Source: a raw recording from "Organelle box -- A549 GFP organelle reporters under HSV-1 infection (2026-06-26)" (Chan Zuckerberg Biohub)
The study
Live A549 human lung adenocarcinoma cells, each well carrying one GFP-tagged organelle marker, are filmed either uninfected or infected with mCherry-tagged herpes simplex virus 1 at MOI 3, on a spinning-disk confocal. The collection pairs organelle reporters with label-free phase, DNA and virus signals.

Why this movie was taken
It is one uninfected control field for the actin marker, which was filmed in 9 control and 32 infected fields; it was not picked for any event. Top left: GFP-tagged ACTB (actin cytoskeleton), the archive's maximum projection, which may not span the cells' whole depth. Top right: phase reconstructed from brightfield, one plane. Bottom left: the virus's mCherry channel, one plane; no virus was added to this well. Bottom right: Hoechst (DNA), one plane. There are 7 frames, at 0, 3, 6, 9, 12, 15 and 18 h after virus was added to the infected wells; 0.352 µm per pixel. Cells can move, divide or detach unseen between frames. Fluorescence is shown with gamma 0.7 and fixed contrast; the brightest parts can saturate. Bleaching, drift and focus are not corrected. Fields of one well may overlap and are not independent replicates.

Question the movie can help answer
Without virus, how do the actin reporter, cell shape, cell number and nuclei look over 18 h, and what, if anything, changes?

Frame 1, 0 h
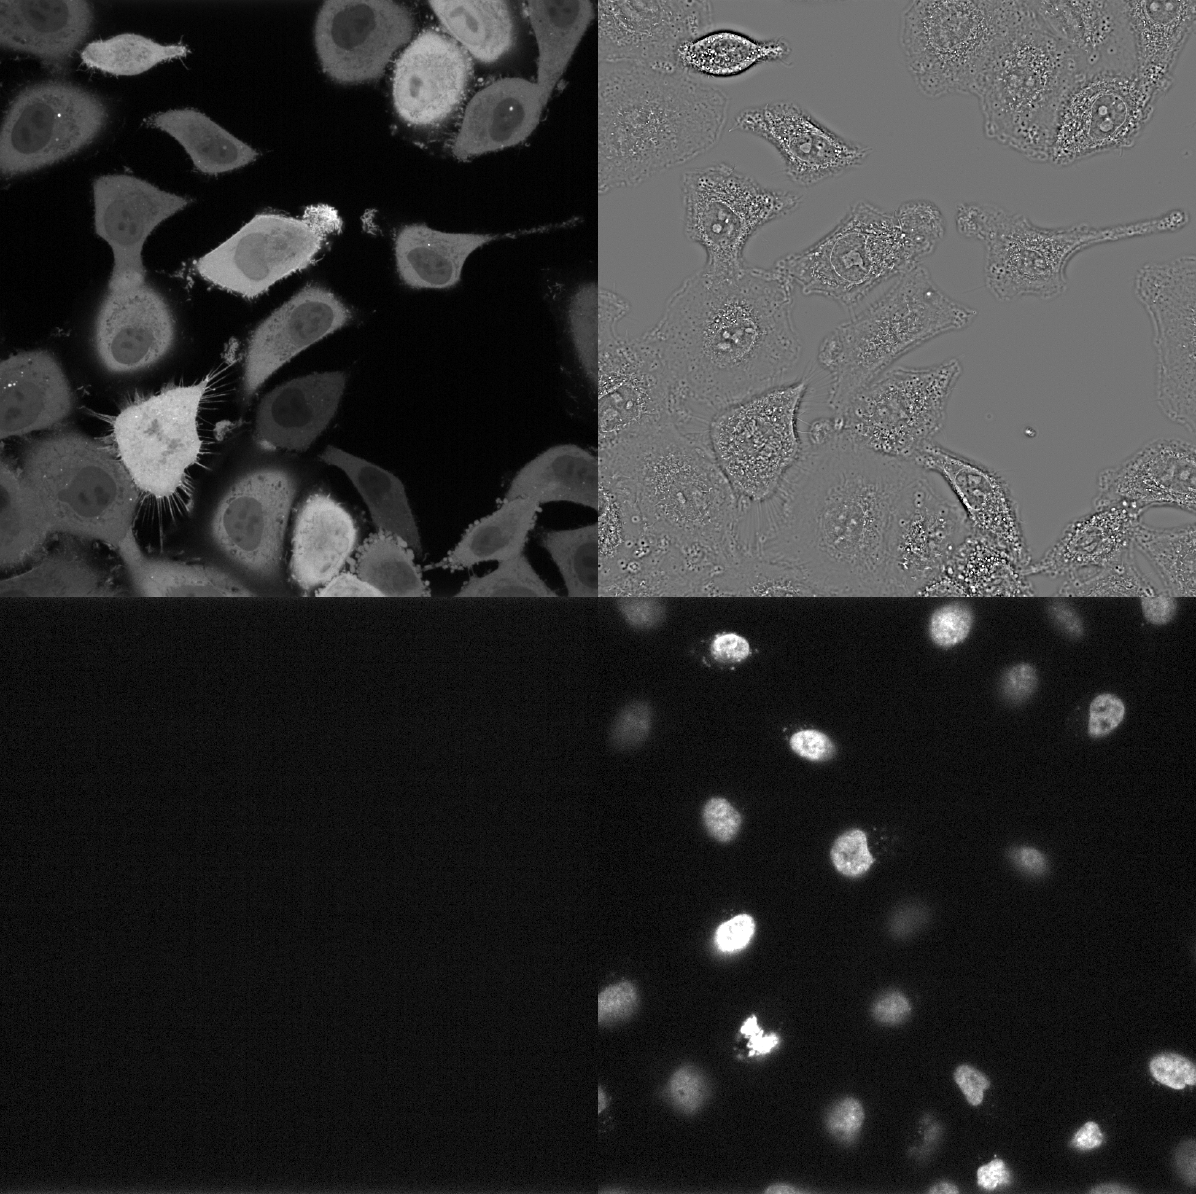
These A549 lung carcinoma cells carry GFP-tagged β-actin, which reports both soluble monomer and filaments. Actin normally cycles between the two: polymerization pushes out protrusions, while myosin pulling on filaments sets cortical tension, cell shape and rounding at division. The infected wells ask how HSV-1 alters this; this uninfected well shows what the cells do by themselves over 18 h. Its mCherry channel is dark, as expected.

At 0 h the culture is subconfluent, with 29 nuclei, 11 of them cut by the frame edge, and open substrate for spreading, migration and growth. Much of the reporter looks diffuse, so soluble actin probably dominates over the few resolvable bundles. It is dimmer in most nuclei and lowest in nucleoli. Brightness differs widely between neighbours, probably through differences in expression and cell thickness.

Cells at the edges of gaps carry fine protrusions, one has a long thin process, and a bright cell bears a dense actin-rich tuft, perhaps a ruffle or cluster of blebs. A second bright cell near the upper edge is small, spindle-shaped and thick in phase, with an actin-spiked tip. Rounded surface bulges on some lower cells suggest blebbing. One very bright cell appears to be in mitosis: its chromatin is compact and irregular, GFP-actin shows no nuclear boundary, and radiating spikes resemble the retraction fibres that anchor rounding cells. The scattered chromatin suggests prometaphase or imperfect alignment; one frame cannot distinguish them.

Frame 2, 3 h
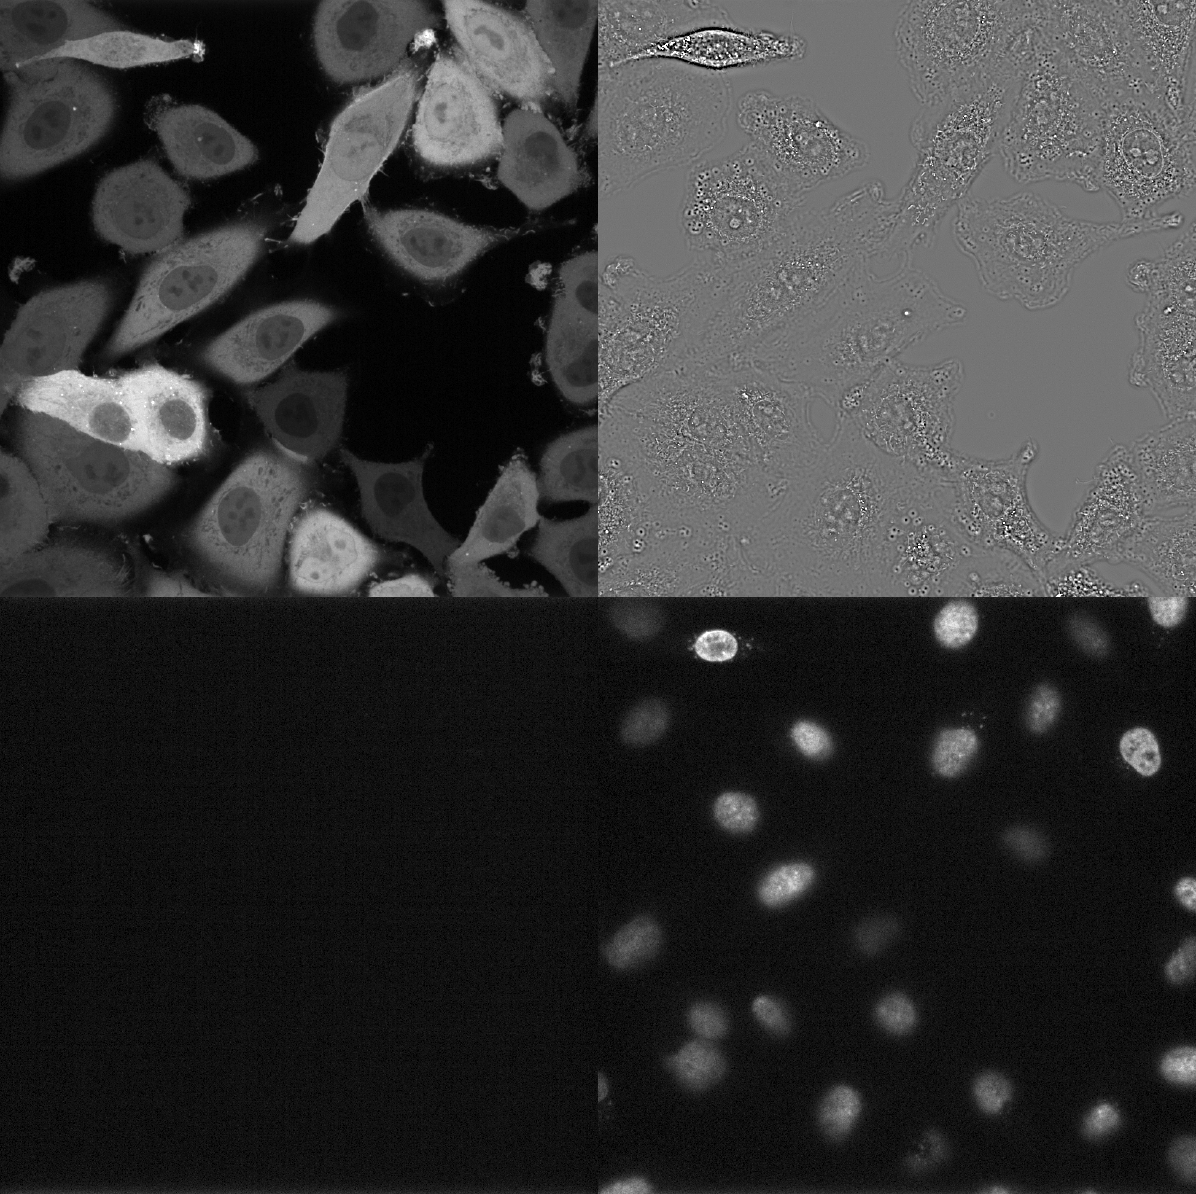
The mitotic cell has divided, confirming the earlier reading. Two equally bright, touching daughters now lie where it stood, each with one smooth nucleus, about 21 µm apart. Their DNA has decondensed, and GFP-actin is again dimmer inside the nuclei, so the envelopes have re-formed; in other cells exportin-6 carries actin out of the nucleus (PMC6694222). The radiating fibres are gone and the daughters have flattened, probably respreading as mitotic cortical tension relaxed. Whether a cytoplasmic bridge still joins them cannot be told. No chromatin fragment is obvious beside either nucleus, so the scattered chromosomes did not cause a gross segregation failure.

The tuft-bearing cell has probably migrated about 50 µm and elongated, with the dense actin still at its advancing end. That favours a protrusive front over a trailing remnant, though ruffles and blebs remain possible. The separate spindle-shaped cell has stayed in place and drawn out at both ends, with a small bright knob at one tip. The cell with the long process has also stayed nearly in place while spreading a thin lamella, clearest in phase. A lower cell has lost the blebs it bore at 0 h, so they were transient, and the virus channel stays dark.

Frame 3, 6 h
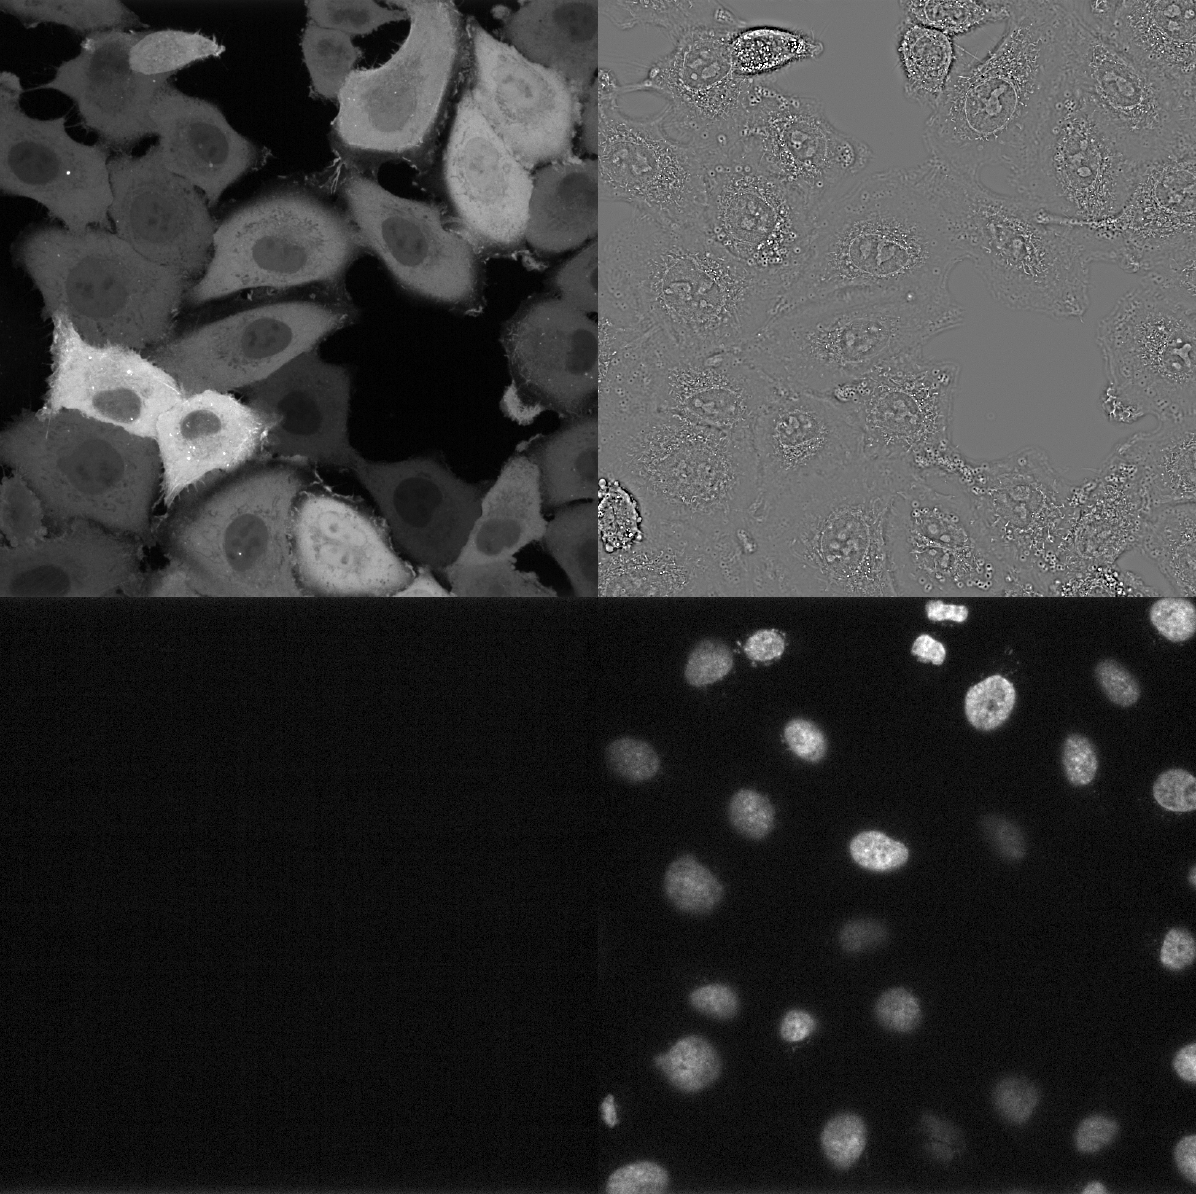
The culture keeps proliferating and its cells keep moving. At the upper edge, a cell with one large nucleus at 3 h has apparently divided: two small, compact nuclei now lie in adjoining rounded cells of similar dim GFP-actin, consistent with telophase or very early G1. At the left edge, a rounded cell holds a narrow DNA bar about 10 µm long, perhaps a metaphase plate seen edge-on. Its Hoechst is weaker than in the other mitotic cells and its margin is blebbed, so a stressed or out-of-focus cell is not excluded.

The earlier daughters remain in contact, but their nuclei have separated to about 30 µm. Both have become angular, with short actin spikes along their margins, as expected if new protrusions and adhesions follow post-mitotic spreading; some spikes could be retraction fibres. Their bright puncta may be actin aggregates or vesicle-associated actin.

The tuft-bearing cell has advanced about 20 µm more and spread into a broad crescent beside the upper-edge pair. Its tuft is gone, so that protrusion was transient, and its nucleus has enlarged by nearly a third, as growth toward division or flattening would produce. The separate spindle-shaped cell has shortened and shifted about 17 µm. Cells to the left have spread into a more continuous sheet, while a large gap persists. The virus channel remains dark.

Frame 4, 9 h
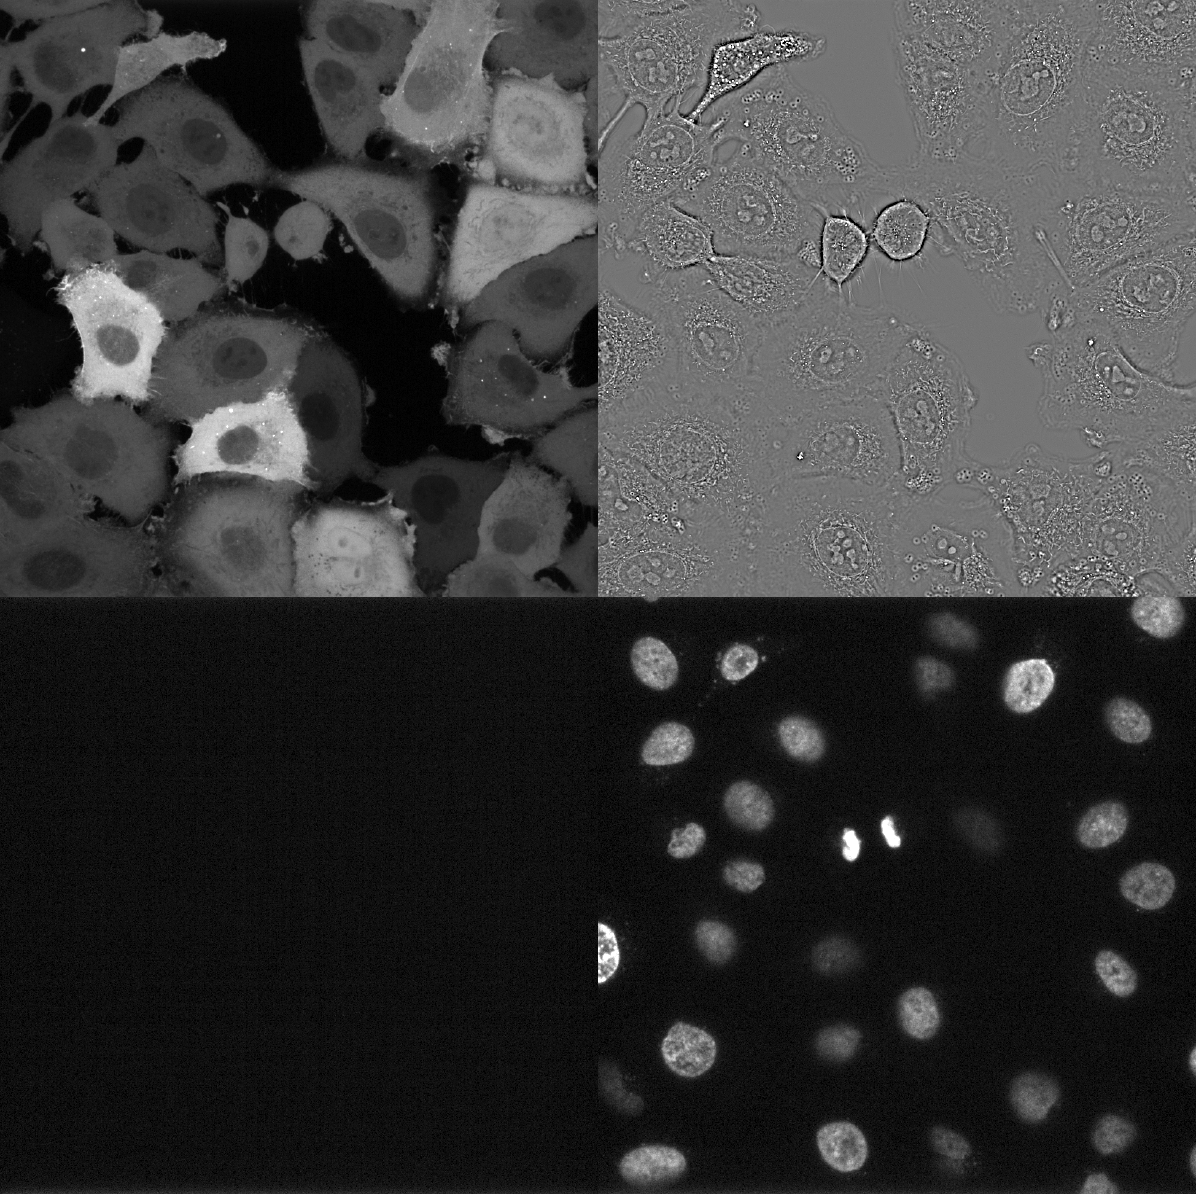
Division continues in the uninfected culture, with one event caught in telophase. The cell with the bean-shaped nucleus beside the large gap has become two small daughters joined in phase by a narrow neck. Their chromatin is still in compact bars about 15 µm apart, and fine retraction fibres remain on the substrate, so actomyosin has nearly finished the furrow before nuclei re-formed. Another cell, farther left, has probably divided too: two small nuclei about 24 µm apart in low-reporter cells replace its large one, and phase shows these cells also tapering to a shared neck.

The upper-edge pair, rounded at 6 h, now has flattened cells and larger, dimmer nuclei, confirming mitotic exit. The bright daughters have lost contact, their nuclei going from about 30 to 56 µm apart with another cell between them; no bridge is visible, so abscission is probably complete. Where the left-edge cell was rounded, a flattened cell holds a lobed nucleus, possibly its descendant.

The formerly tufted cell has moved about 15 µm more and stays broadly spread, with one large nucleus. The small spindle-shaped cell has grown a long process opposite its actin-rich tip. At the left edge a nucleus and granular cytoplasm occupy an area almost without GFP, so some reporter-dark space holds a cell expressing little or no reporter. The virus channel stays dark.

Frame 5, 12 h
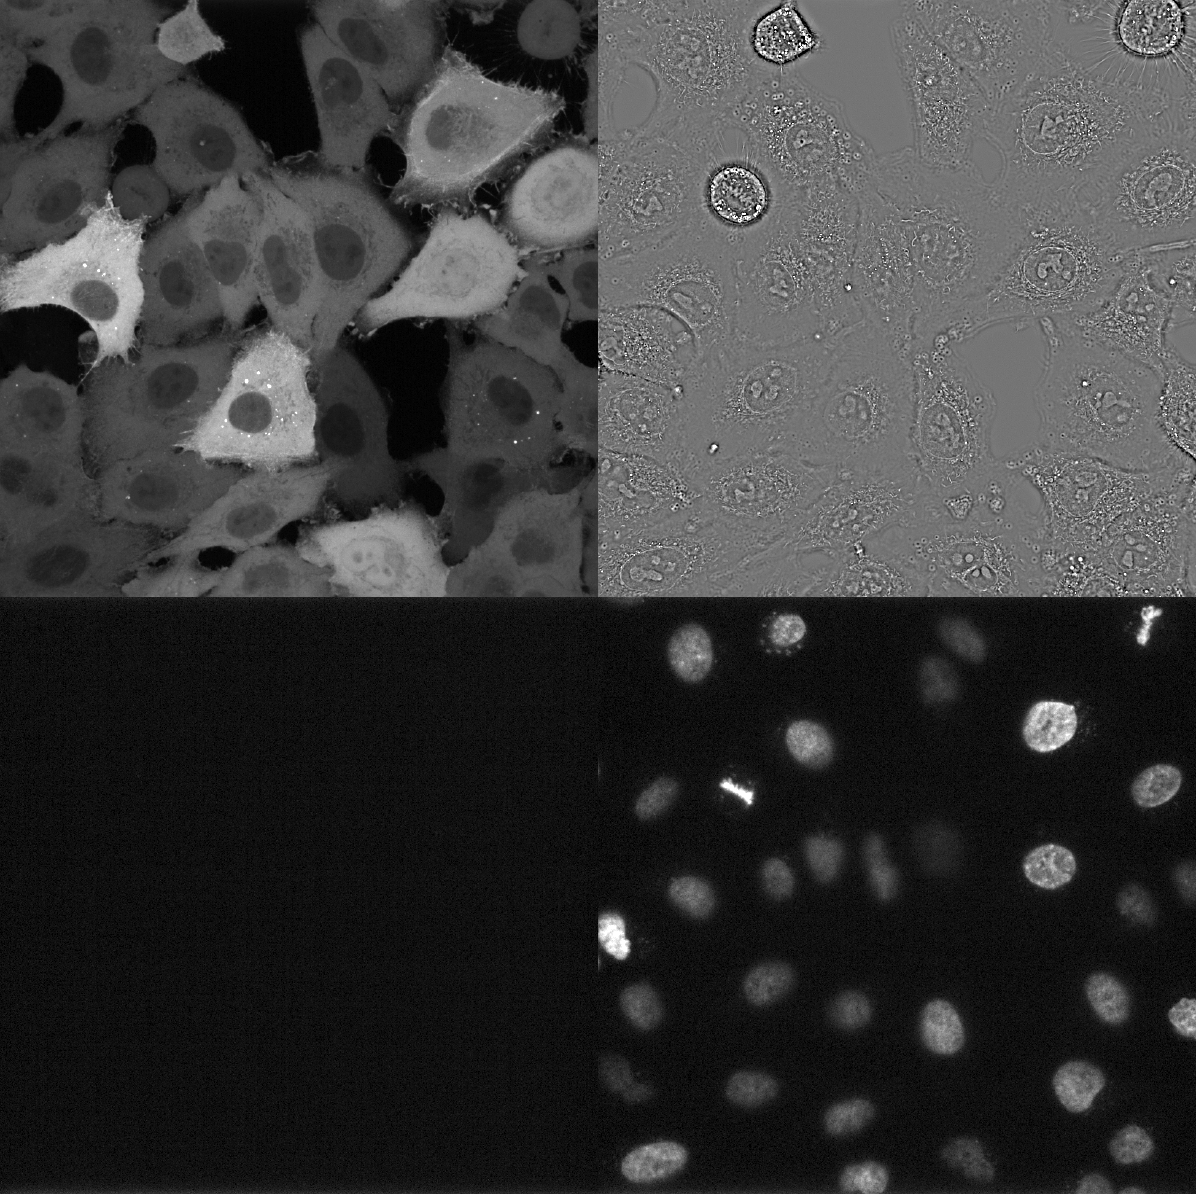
The culture is closing its open space through both post-mitotic spreading and migration. The telophase daughters have probably flattened into the low-reporter cells now filling part of the gap: two nuclei about 20 µm apart have re-formed near their former position, with GFP-actin again dimmer inside. One of these nuclei is long and waisted, so its shape is irregular soon after mitosis. A brighter cell to the right has moved about 28 µm into the remaining space, drawing out a tapered end.

Two more cells are in mitosis. Left of centre, a rounded cell holds a metaphase plate about 13 µm long, edge-on; at the upper right edge, another has a less even plate, perhaps not fully aligned. Retraction fibres anchor both, as actomyosin tension rounds the cell bodies.

The earlier bright daughters have separated further, to about 70 µm. The formerly tufted cell remains spread, with actin bundles along its margin and a large, strongly Hoechst-stained nucleus, as a cell preparing to divide might have. The spindle-shaped cell has lost its long process and become compact; its nucleus is not condensed, so retraction is likelier than death. The virus channel stays dark.

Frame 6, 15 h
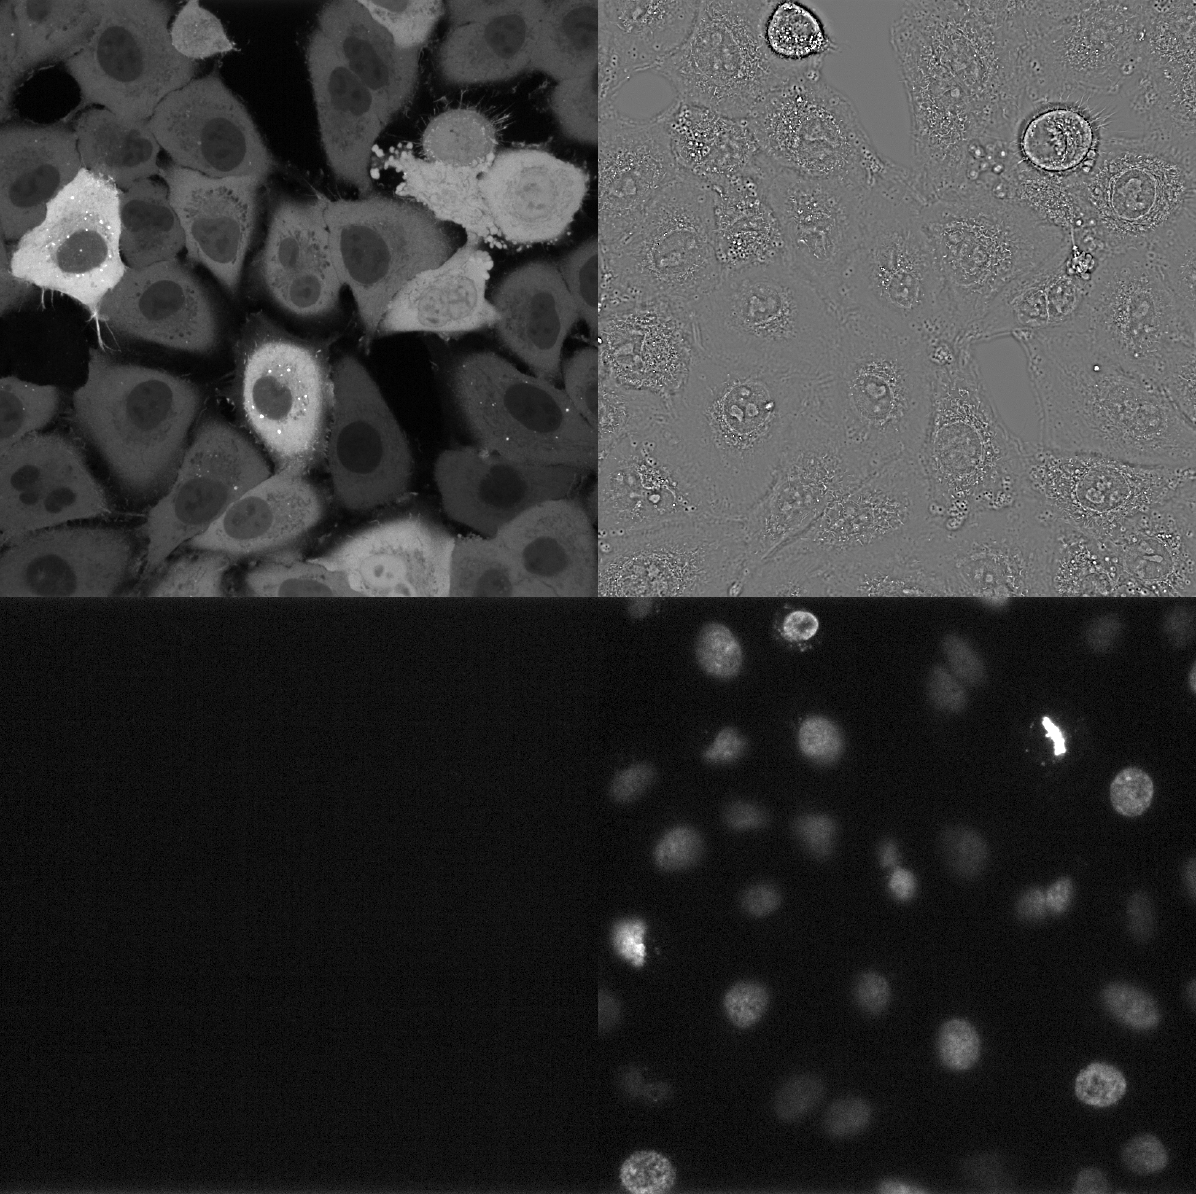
Division continues: both cells in mitosis at 12 h have probably completed it. Near each former position lie two low-reporter cells with decondensed nuclei about 26 µm apart. The cell that bore the actin tuft at 0 h has now entered mitosis, after migrating, spreading and enlarging its nucleus; rounded and spiky, it holds an edge-on plate about 15 µm long, consistent with metaphase. Next to it, bright actin-bearing cytoplasm ends in bead-like blebs, suggesting cortex detachment or retraction. The Hoechst plane shows no nucleus in that piece, so it may be an extension of a bright neighbour.

Some nuclei are irregular even without virus. The waisted nucleus of one probable telophase daughter now appears as two unequal lobes or bodies, and the tapered bright cell's nucleus is deeply lobed or double, with a dividing line in phase. Imperfect segregation, failed cytokinesis or mechanical deformation could contribute.

The bright daughters are now about 86 µm apart. Many margins look smoother in GFP-actin and the reporter covers slightly less area, but phase still shows spread cells and a narrower gap, so a focal shift may exaggerate retraction. The spindle-shaped cell remains compact; its bright peripheral chromatin was already present at 3 h, so it is not a new sign of death. The virus channel stays dark.

